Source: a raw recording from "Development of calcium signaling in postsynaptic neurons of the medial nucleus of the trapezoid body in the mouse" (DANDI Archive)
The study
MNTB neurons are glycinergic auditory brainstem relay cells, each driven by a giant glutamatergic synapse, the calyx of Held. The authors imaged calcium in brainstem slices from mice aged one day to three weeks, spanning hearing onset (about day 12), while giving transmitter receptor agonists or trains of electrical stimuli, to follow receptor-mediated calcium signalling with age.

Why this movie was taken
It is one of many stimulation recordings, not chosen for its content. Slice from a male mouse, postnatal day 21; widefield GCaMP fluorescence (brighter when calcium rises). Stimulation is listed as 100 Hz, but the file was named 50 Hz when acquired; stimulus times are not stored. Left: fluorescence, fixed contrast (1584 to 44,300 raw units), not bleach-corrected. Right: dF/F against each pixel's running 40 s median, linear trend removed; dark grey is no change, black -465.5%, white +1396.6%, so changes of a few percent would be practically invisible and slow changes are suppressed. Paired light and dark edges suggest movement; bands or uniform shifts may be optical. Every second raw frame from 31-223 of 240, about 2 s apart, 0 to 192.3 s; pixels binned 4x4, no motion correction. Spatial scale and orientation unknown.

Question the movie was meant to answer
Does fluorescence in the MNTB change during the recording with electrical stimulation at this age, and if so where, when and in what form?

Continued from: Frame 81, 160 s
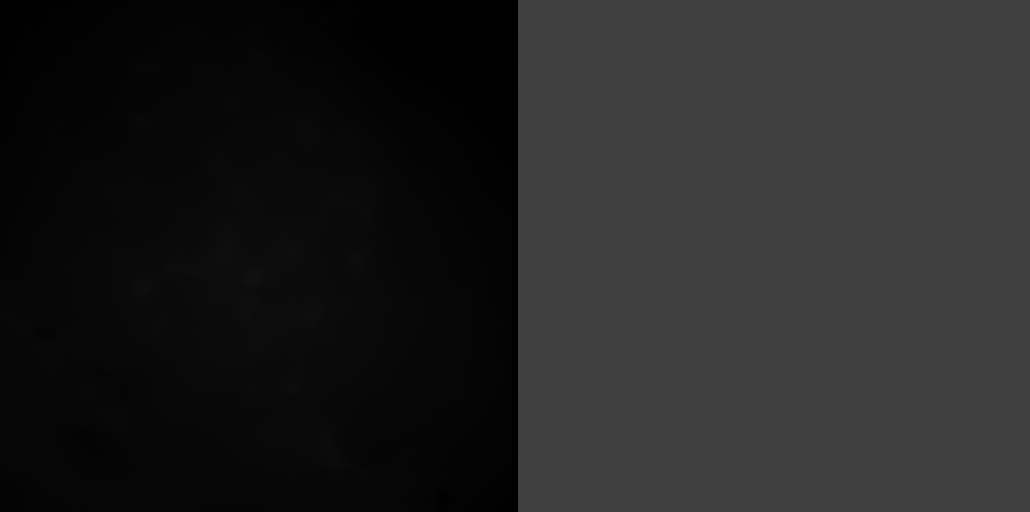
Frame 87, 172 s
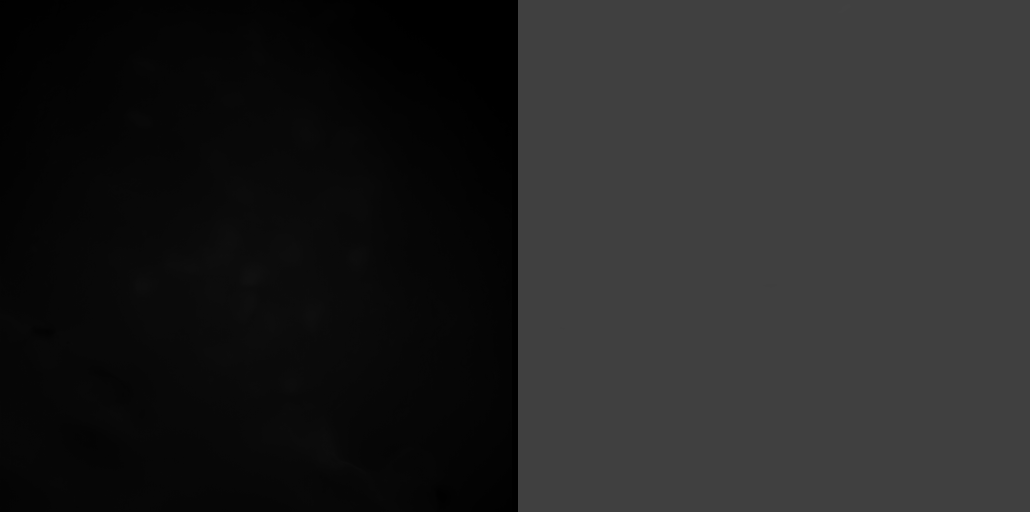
The bright central MNTB soma keeps declining slowly from 160 to 172 s, to roughly 35% above its early contrast with the haze, while the other patches hold their arrangement and fade slightly together with the neuropil, as expected of bleaching or a slow focus change. No soma or patch of neuropil brightens as a driven cell would. The dark mottling at 160 s gives way to a faint brightening at the extreme margins at 162 and 164 s without advancing toward the cluster, which further weakens a glial wave. The flecks at 166 s are small falls at the margins and at tissue edges. The minute speck at 172 s lies at the edge of the central soma itself and is also a fall, so it is not calcium entering; the soma's slow dimming plus slight movement explains it.

The tissue's maturity may also help hide a response. Trapezoid body axons gain thicker myelin after hearing onset in mice (PMC5566870), and myelin scatters light. Haze from out-of-focus tissue would then probably dilute any fractional rise in a responding soma. That remains inseparable from unrecruited fibres, small calcium entry or no train.

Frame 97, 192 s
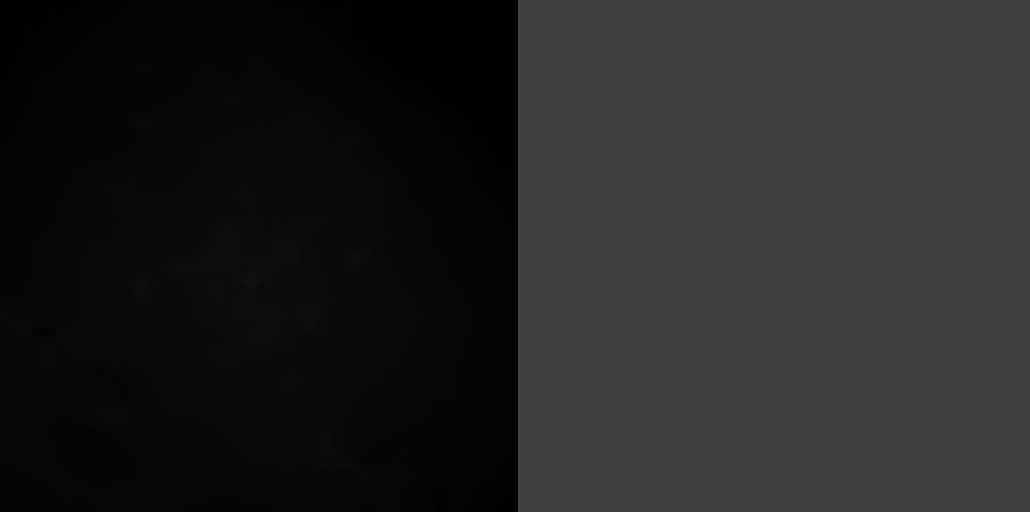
The MNTB ends the recording with no synchronous response from 172 to 192 s. The central soma has settled about a third further above the haze than at the start, and the other somata and neuropil are about 4% dimmer than at 0 s, a slow loss that fits bleaching. The margins still flicker at times, and the faint dF/F flecks at 192 s are falls at edges of dark tissue gaps, which report slight movement.

Over the whole movie, one soma brightened slowly from about 50 s, steepest at 80-105 s, held to about 140 s and partly declined. It did so alone and without a step, so it is poor evidence for calyx-driven spikes; slow calcium loading is the likeliest cause, with focus not excluded. The 80 s burst was corrupted data. No large group, neuropil or glial response was visible at the times shown. That would fit mature neurons admitting little calcium per spike and clearing it well, but failed fibre recruitment, weak GCaMP expression, and brief or small responses remain possible. Stimulus times, and dF/F from individual somata on a narrow scale with haze subtracted, would help separate them.

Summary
Each MNTB principal neuron converts the glutamate output of one calyx of Held into precisely timed glycinergic inhibition. In other work, spikes and glutamate receptors admit calcium, which buffers, pumps and exchangers then clear. By P21, brief spikes and reduced NMDA currents probably keep each entry small, so only a sustained train might load the soma visibly.

In this movie, a cluster of dim, rounded patches, probably somata, stayed in place from 0 to 192 s, fading by a few percent as expected of bleaching. They never brightened together. One soma, the brightest in the centre, rose alone: from about 50 s, most steeply at 80-105 s, to about 45% above its early contrast with the haze, held to about 140 s and then partly declined. That is only about 3% of the total signal there, and the slow dF/F baseline hid it. Two opposite margins of the field flickered by up to about 3% (36, 62, 116 s and repeatedly from 134 s) without involving the cluster. At 80 s a huge signal filled a straight-edged band for one sample; its extreme scatter between neighbouring points fits corrupted image data, not calcium or light. No delayed glial wave or gross swelling was visible.

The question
The movie answers the question only partly. Fluorescence changed in three ways: the one-sample burst at 80 s and the flicker at the margins, neither biological in form, and the slow rise of one central soma. That rise began before the burst, had no step and spread to no neighbour, so it does not look like a response to an electrical train; slow calcium loading is the likeliest reading, and a focus change is not excluded.

The other somata showed no shared rise above about 0.6% of total signal between nearby samples. Because haze makes up more than nine tenths of that signal, this still allows a rise of several percent in the cells themselves. Other slices of the same age in this study show larger tissue-wide changes near 90-100 s, in one case of several percent but mixed with movement; nothing comparable occurs here. A stimulus-evoked response cannot be ruled out: stimulus times are missing, the frequency is uncertain, brief events could fall between samples or under the burst, and it cannot be told whether the fibres were recruited.

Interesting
1. One soma brightened slowly for about a minute and recovered only partly while its neighbours stayed level. I am confident of the brightening, since the cell kept its outline and place; calcium overload in a stressed cell is a guess. A viability dye, a calcium-insensitive reference protein and focus control would test it.

2. Apart from that cell, neurons and glia showed no large spontaneous events over 192 s. This could reflect mature MNTB neurons resting quietly without cochlear input, but weak expression or poor slice health would look similar; confidence is low. Unstimulated recordings across ages, ending with high potassium or glutamate, would test it.

3. Some probable somata are persistently brighter than their surroundings. They could express more GCaMP or hold higher resting calcium; I am confident of the contrast, not its cause. A principal-neuron marker and ionomycin/EGTA calibration would separate these.

